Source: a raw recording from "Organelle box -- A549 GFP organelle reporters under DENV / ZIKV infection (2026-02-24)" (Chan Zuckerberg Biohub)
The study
Live A549 human lung adenocarcinoma cells, each well carrying one GFP-tagged organelle marker, were imaged in 3D every 6 h on a spinning-disk confocal, in two uninfected wells, one dengue-virus well and one Zika-virus well.

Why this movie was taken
It is one of nine Zika-virus fields (well D1) with this marker, part of a collection for comparing organelles with and without infection; nobody chose it for what it shows. Left panel: GFP-tagged MAP4, a marker for microtubules, as the archive's maximum projection, which may not span the cells' whole depth; reduced in size, gamma 0.7, fixed contrast, brightest parts can saturate. Right panel: label-free phase of the same field, one plane, reconstructed from brightfield. Scale 0.352 µm per pixel. Only 4 frames, at 0, 6, 12 and 18 h after the first frame; filming began a few hours after virus was added, exact time and dose not given. No channel reports which cells are infected. Cells can move, divide or detach unseen between frames. Bleaching, drift and focus were not corrected. Fields of one well may overlap and are not independent replicates.

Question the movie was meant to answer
In a well given Zika virus, do the MAP4-GFP pattern, cell shape or cell number change over 18 h, and if so, how?

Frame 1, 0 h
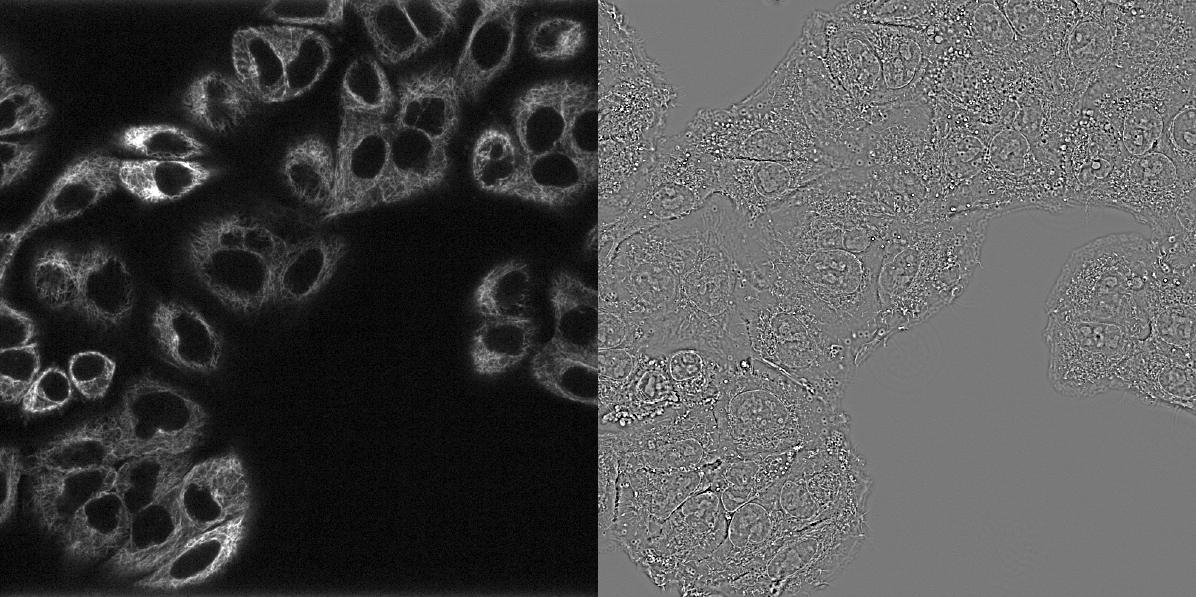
These A549 cells are epithelial-like and grow as cohesive islands, covering about 71% of the field, with bare substrate still open to spreading in a large gap between islands and a smaller bay above the left sheet. Each cell's microtubules serve as tracks for dynein and kinesin, position the ER, Golgi and nucleus, and are rebuilt into a spindle at division. MAP4 binds along the microtubule lattice and stabilises it, so MAP4-GFP reports decorated microtubules, though extra MAP4 may itself stabilise them.

Zika virus replicates on remodelled ER. In A549 cells its replication vesicles first surround the nucleus, then gather on one side at the microtubule-organising centre; a microtubule cage encloses them and the nucleus, and vimentin cages them by 30 h [PMC13288479]. Later the virus can kill cells. The experiment asks whether such changes appear here.

For now the cells keep an interphase array: fine filaments mesh around nuclei that exclude MAP4, and no spindle is evident. Several cells concentrate signal on one side of the nucleus, sometimes at an indentation, probably around the centrosome and Golgi. Cells in the uninfected wells do this too, so it does not identify infection. Brightness differs between neighbours, probably from unequal expression and cell thickness. Phase shows flat lamellae reaching beyond the MAP4 signal, so the projection probably misses thin basal cytoplasm. A few small, compact cells could be recent daughters or poorly spread cells, and some cells already hold small round granules. Widespread rounding or loss is not apparent, and this becomes the baseline, already hours after virus was added.

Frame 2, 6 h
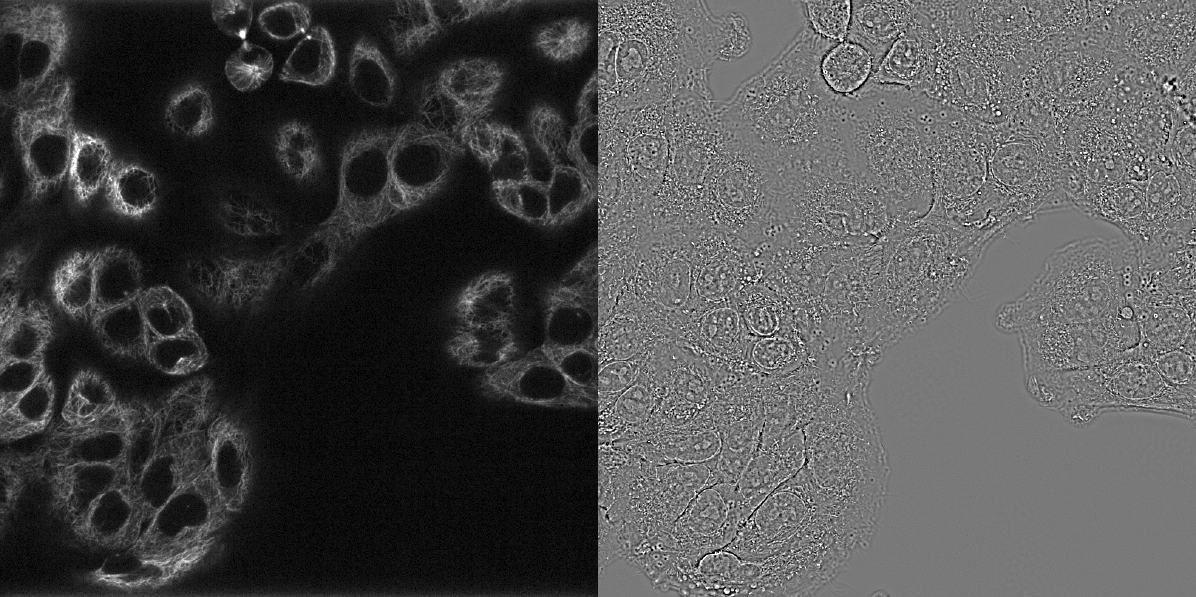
The cells are still proliferating and spreading, so at least some can complete the microtubule rebuilding of mitosis. At the upper edge, two neighbouring pairs are each joined by a bright MAP4 spot, most likely the midbody, where antiparallel microtubules from the former spindle are packed together before abscission. In one pair the cells are still rounded in phase. In one of these daughters, microtubules radiate from a focus on the far side of the nucleus from the bridge, where a former spindle pole would lie, so this is probably its centrosome rebuilding the interphase array. The other pair looks flatter and is probably further along in re-spreading. This makes recent division a likelier explanation for the compact cells seen earlier, although individual cells cannot be followed across 6 h.

Islands on opposite sides of the gap have pushed lamellae toward each other, and cells have also filled most of the smaller bay above the left sheet. Covered area rises from about 71% to 78%. Margins advancing in opposite directions cannot come from drift; actin probably drives this spreading. Interphase cells keep filamentous meshes, and their one-sided perinuclear concentrations resemble baseline. Central cells show faint mesh without clear nuclei, probably a change in sampled depth. No consistent perinuclear cage or widespread death has appeared, but the dividing cells' infection status is unknown.

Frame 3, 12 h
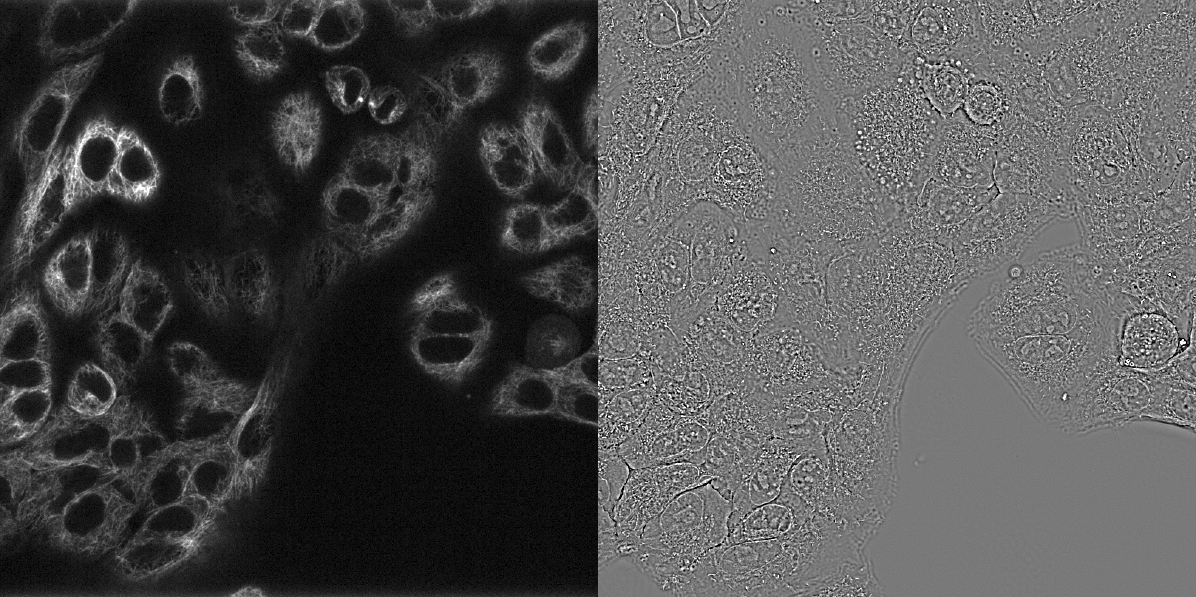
The cells are still cycling and closing the gap while keeping extensive microtubule arrays. A new pair of small cells, round in phase, appears in the upper middle with bright MAP4 where they face each other, most likely late-division daughters. The rounded pair seen at 6 h is no longer evident, consistent with re-spreading. In the right-hand island another cell has rounded, lost its interphase mesh and gathered a small, dim, brush-like MAP4 focus at its centre over a diffuse cytoplasmic signal. Rounded cells in the uninfected wells look the same, so it is most likely in mitosis with a spindle partly in the sampled depth, rather than dying.

The facing margins have advanced and nearly meet near the top of the gap, and the smaller upper bay is no longer open within the field; about 83% is covered. Along the left island's concave edge, MAP4 filaments now lie close to the margin and run parallel to it, probably aligned by cell elongation and edge tension. Cells on that island's convex edge already had such filaments earlier, so this is a common edge-cell arrangement.

Some cells retain one-sided perinuclear concentrations, but no consistent cage has spread through the population. One upper central cell is packed with round granules, about 1 µm across, in phase. Zika causes vacuolation in other cells, but these granules look optically dense rather than watery, uninfected wells hold similar cells, and lipid droplets are at least as plausible. Its MAP4 mesh persists.

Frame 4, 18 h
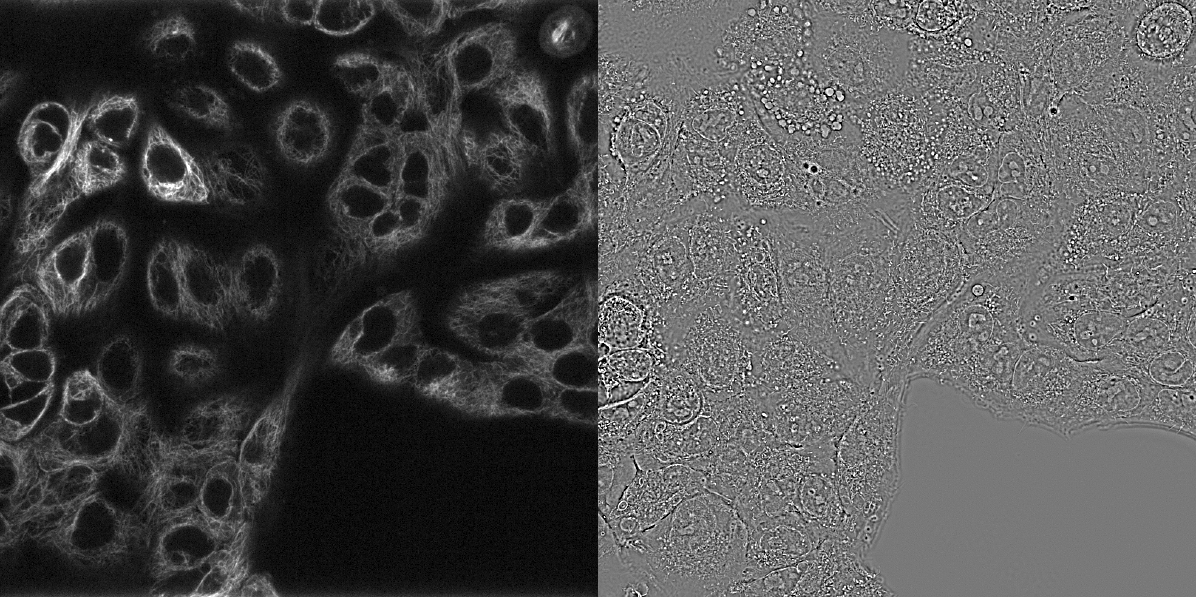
The sheet is still proliferating and has joined across the top of the gap, where the leading cells of the right-hand island have filled the remaining wedge and now meet the left sheet. The rest of that island's lower margin has barely moved since 12 h, and about 85% of the field is covered. At the upper right, a round cell holds a compact, bright MAP4 structure in its centre, most likely a spindle and the clearest evidence of mitosis so far. The round daughter pair from 12 h is gone, and so is the rounded cell in the right-hand island, where only flat cells now lie. Both fit re-spreading after division, though neither was followed.

Central cells that had shown only mesh now show MAP4 around clear nuclei. Because neighbours changed together, this is probably a shift in sampled depth rather than new perinuclear cages. Filaments persist, and one-sided concentrations remain confined to some cells.

Large round vesicles, up to about 2.5 µm across, now crowd a cell in the upper-central region in phase. A granular cell beside it closely matches the one seen at 12 h and still holds small granules, so the large vesicles probably belong to a neighbour. Bright like nucleoli in phase, they look denser than fluid-filled vacuoles, and cells equally loaded occur in uninfected wells. Lipid droplets or other dense storage bodies are therefore likelier than Zika-induced vacuolation, which remains possible.

Over 18 h, this field shows growth and spreading without widespread microtubule collapse or cell loss. In other work A549 rounding began around 24 h after a moderate Zika dose and later at lower doses [PMC9431523], so without infection status or dose, neither resistance nor a viral effect can be inferred.

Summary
Microtubules organise each A549 cell's interior and are dismantled and rebuilt at every division; MAP4-GFP reports the decorated part of that array. At 0 h, cohesive islands carried interphase meshes around MAP4-free nuclei, some with signal concentrated on one side, probably near the centrosome and Golgi. At 6 h, two pairs were joined by bright spots, most likely midbodies, and one rounded daughter's microtubules radiated from a focus opposite the bridge. Another likely daughter pair and a rounded, probably mitotic cell appeared at 12 h, and a clearer spindle in a round cell at 18 h, so some cells kept entering and finishing mitosis.

Meanwhile the islands spread, probably by actin-driven lamellae, from about 71% to 85% of the field. A small upper bay filled by 12 h, and the main gap nearly closed near its top by 12 h and joined there by 18 h. Filaments along the left island's concave edge ran parallel to it from 12 h. One upper central cell was granular at 12 h, and at 18 h large vesicles crowded what is probably its neighbour. Interphase arrays persisted throughout, although changing sampled depth altered how clearly nuclei showed in central cells.

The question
The movie answers this partly. MAP4 stays filamentous in interphase cells in all four frames; one-sided perinuclear concentrations are present at 0 h, do not become stronger or more common, and never become a consistent cage across the population. In A549 cells Zika gathers its replication vesicles on one side of the nucleus inside a microtubule cage [PMC13288479], so a one-sided concentration is the relevant sign, but uninfected wells show such concentrations at least as strongly. Shape changes reflect spreading, edge alignment and transient rounding in division (6 to 18 h). The covered area grows, and cell number probably rises, but migration into the field and unseen losses prevent a firm count. Uninfected fields also spread, divide and contain vesicle-laden cells, so nothing here stands out as viral. With no infection marker, a late baseline and an unknown dose, and with A549 rounding reported from about 24 h at a moderate dose [PMC9431523], neither a Zika effect nor its absence can be concluded.

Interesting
1. Large vesicles appear in an upper central cell between 12 and 18 h, beside a cell that probably stayed finely granular. Dense in phase and matched in uninfected wells, they are most likely lipid droplets or other storage bodies; cultured A549 cells can accumulate lipid inclusions [PMC5085087]. Endosomal or ER-derived vacuoles remain possible. The vesicles are clear, their identity is not. Viral envelope staining with lipid, ER and lysosome dyes, compared across wells, would test this.

2. Microtubules align along the concave margin at 12 and 18 h. A contractile actomyosin cable may be stretching the edge cells and helping close the gap, but filaments already ran parallel to the same island's convex edge at 0 and 6 h, so elongation along any free edge may suffice. The alignment is clear, the cable a guess. Actin and myosin imaging, laser cutting and myosin inhibition would test it.

3. Several closely packed MAP4-free profiles share one surrounding mesh in the upper central group at 18 h. They could be a multinucleate cell, from failed cytokinesis or fusion, lobed nuclei, or simply crowded neighbours. Similar clusters occur in uninfected wells, so they need not involve virus. Confidence is low. DNA and membrane labels with imaging every few minutes would decide.

